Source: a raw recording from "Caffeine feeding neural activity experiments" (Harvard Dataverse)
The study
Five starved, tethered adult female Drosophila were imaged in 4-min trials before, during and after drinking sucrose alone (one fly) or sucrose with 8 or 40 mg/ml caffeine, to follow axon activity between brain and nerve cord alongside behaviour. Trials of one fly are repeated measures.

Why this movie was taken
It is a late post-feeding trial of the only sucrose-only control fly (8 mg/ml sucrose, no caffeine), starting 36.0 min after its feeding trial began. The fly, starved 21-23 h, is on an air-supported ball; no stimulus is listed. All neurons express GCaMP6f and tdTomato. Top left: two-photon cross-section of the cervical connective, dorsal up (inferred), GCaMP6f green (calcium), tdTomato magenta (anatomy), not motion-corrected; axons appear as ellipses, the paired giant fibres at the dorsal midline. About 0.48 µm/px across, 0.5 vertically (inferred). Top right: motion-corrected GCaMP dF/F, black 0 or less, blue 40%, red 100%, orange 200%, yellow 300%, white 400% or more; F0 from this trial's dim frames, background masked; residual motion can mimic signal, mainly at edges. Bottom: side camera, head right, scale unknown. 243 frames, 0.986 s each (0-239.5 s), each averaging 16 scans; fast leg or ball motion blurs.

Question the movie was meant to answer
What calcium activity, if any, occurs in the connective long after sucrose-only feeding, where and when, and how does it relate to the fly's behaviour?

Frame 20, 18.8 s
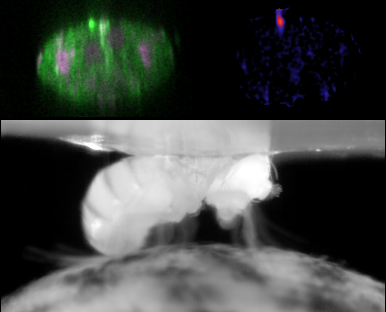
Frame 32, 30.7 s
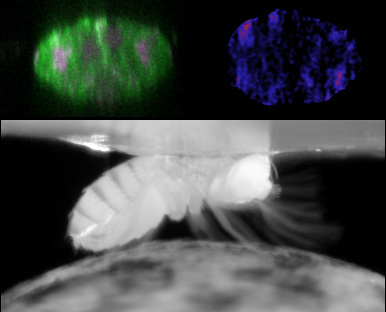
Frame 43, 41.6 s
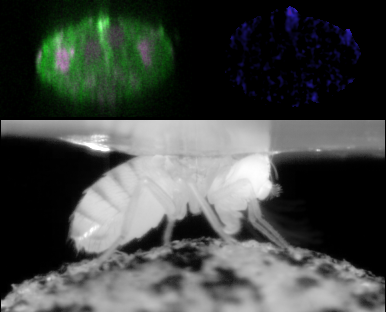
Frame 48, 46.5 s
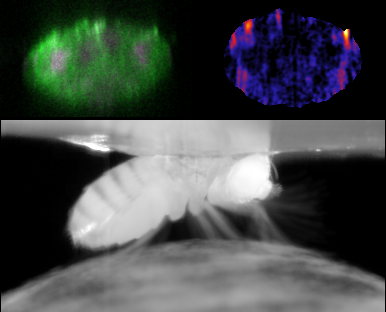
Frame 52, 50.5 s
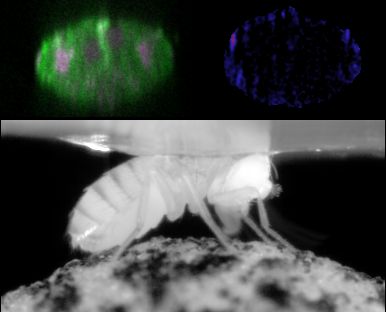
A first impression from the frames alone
One dorsal axon is nearly the only active element in a curled, hind-legs-back movement, and it lags the posture. Seen: in repeated bouts with the abdomen bent under, hind legs swept back and proboscis out, this spot reaches about 100-200% while the rest of the connective is near zero (12.9, 18.8, 228.6, 239.5 s). The raw GCaMP spot is compact with no matching tdTomato change. It is silent early in two curls (213.8 and 237.5 s) and in the still, curled fly at 20.8 s, and it stops within a second of uncurling at 230.6 s. It also fires in some straight-abdomen walking (47.5, 137.6, 150.4 s), so the curl is not required. Inference: it may command or report abdominal or hindleg effort, or belong to a stepping mode such as backward walking or pushing the ball.

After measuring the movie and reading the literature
One walking-linked axon sometimes persists during belly-curled movement
In one fly, a single spot at the top of the neck cord, probably one nerve fibre, brightens in many walking bouts and also in four of seven abdomen-curled bouts when the other walking-linked fibres are quiet.

First, what stands against the finding. The near-isolated activity appears in 4 of 7 curled bouts of one trial and in none of the five curled frames of the same fly 21 minutes earlier, whose two isolated frames have a straight abdomen. The decisive tests, signed ball velocity and leg kinematics at the original rate, could not be run.

What is seen is a real spot. A compact dorsal site, probably one axon, rises in both early and late curled bouts. After registration, raw green more than doubles relative to the still fly; red rises by a third, contrary to the claim, plausibly bleed-through. Control boxes hardly change. Artefact is unlikely in these bouts.

In this movie 17 of 243 frames have the spot bright and the rest near baseline, and 16 of these are curled. When the fly moves curled (28 frames), the lateral walking site averages 13%, against 47% when it moves straight; the spot averages 67 against 26%. So the striking fact is partly the quiet of the other axons.

The lag behind posture holds at 2 of 7 onsets, and correlation is highest at zero lag.

What it signals is open. The spot belongs to walking: 51 of its 68 bright frames are not isolated, and at 15 minutes it follows ball motion and the ensemble. Abdomen flexion predicts it beyond ball blur and general activity in both movies (0.62, 0.50). But the green/red ratio is nearly as high in straight as in curled movement, and highest in straight walking with the spot on. I give 45% to an added recruitment by the flexed, hind-legs-back mode and 35% to an ordinary walking axon. Command or report, and curl against hind legs, cannot be separated.

Moonwalker-type neurons are a lead: dorsal axons active in ball pushing or backward walking, but in tightly correlated pairs, whereas no mirror partner was found here. Ball direction is essentially unmeasured. Proboscis extension fits poorly, since the proboscis is out in silent frames, but that measure is weak.

One standing high-caffeine fly has a similarly placed active spot with no detectable behavioural correlate and some red change; the low-caffeine fly's spot lies elsewhere.

One-second averaging could create or hide a one-frame lag, and binning could merge axons, but neither would produce the green rise.

The passages read of the source describe walking fluctuations and caffeine waves, not this. The nearest opened paper is PMC6197219, and dorsal walking axons are known. New is only the isolation, in one fly and one trial.

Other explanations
(1) Ordinary walking axon; only the rest of the ensemble changes in curls. About 35%. For: 15 min movie, spot correlates with ball 0.63, lateral site 0.69, rest 0.68; the green/red result. Against: partial correlations with curl.
(2) Moonwalker-type backward-walking or ball-pushing neuron. About 10%. For: hind legs back, little foreleg reach; dorsal MANs fire with pushing, MDNs before backward walking. Against: those pairs correlate 0.93-0.96 left-right and my presumed mirror box does not change, though a partner elsewhere or in the dimmer right side could be missed; one readable ball shift (20->21, dx -30, NCC 0.94, null 99th percentile 0.89) suits forward walking or yaw. Direction is essentially unmeasured.
(3) Proboscis-extension axon. About 5%. For: proboscis out in many curl frames. Against: out in silent 217 and 241-242, correlation -0.06; the box also catches a resting foreleg, so this test is poor and an integrating cell is not excluded.
(4) Egg-laying or defecation related. Below 5%. oviDN calcium correlates with abdominal movement and locomotion; no egg noticed, not searched for.
(5) Motion or edge artefact. Below 5% in curls (raw green, weak red change); more likely to add to straight-walk dF/F, where the raw image shifts and blurs.

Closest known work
Nearest: PMC6197219 (opened): dorsal MAN axons are ellipses in the same neck view, active when all six legs push the ball; MDNs before backward walking. Differs: sparse lines, correlated bilateral pairs; here one-sided, pan-neuronal, ball direction unknown. PMC9605690 (opened, passages): walking-encoding descending axons spread through the dorsal connective, so a dorsal walking axon is expected; posterior/abdominal movements rare. PMC10076225 (opened, passages): ascending neurons encode walking, pushing, proboscis extension and more; no curled-walking class in the passages read. PMC10356611 (opened, passages): oviDN calcium correlates with abdominal movement and locomotion; imaged at brain cell bodies. PMC9411199 (opened, passages): source; walking-linked activity and caffeine waves. PMC7710706: abstract only. Left as new: one dorsal site active with the walking ensemble quiet in 4 of 7 curl bouts of one trial.

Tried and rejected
Ball direction by frame matching: null NCC 95th percentile 0.85; 91 of 242 pairs passed, few in curls. Streak orientation: curled 0.81, straight 0.80, no difference. Hind-leg-back brightness: correlation 0.32, adds nothing over ball plus curl for dF/F (0.44 both), so hind legs are not separated from curl. Proboscis box contaminated by foreleg. First registration failed on a library argument. High-caffeine fly 1: green 166 on/49 off, but red also 46/30; curl on/off -30.9/-31.1; best pixel correlation with the side view 0.49, within shift nulls 0.34-0.50. Low-caffeine fly: spot 123% curled vs 46% moving-straight, but rest also 28 vs 14.
Averaging and projection: 1 s bins can create or hide a one-frame lag and hide steps; 3x3 binning can merge neighbouring axons; dF/F is clipped at 0 and uses each trial's dim frames, so 'near zero' means not above F0, not silent. None would make a compact green rise with this timing. The first reader's still frames over-weighted isolated frames.

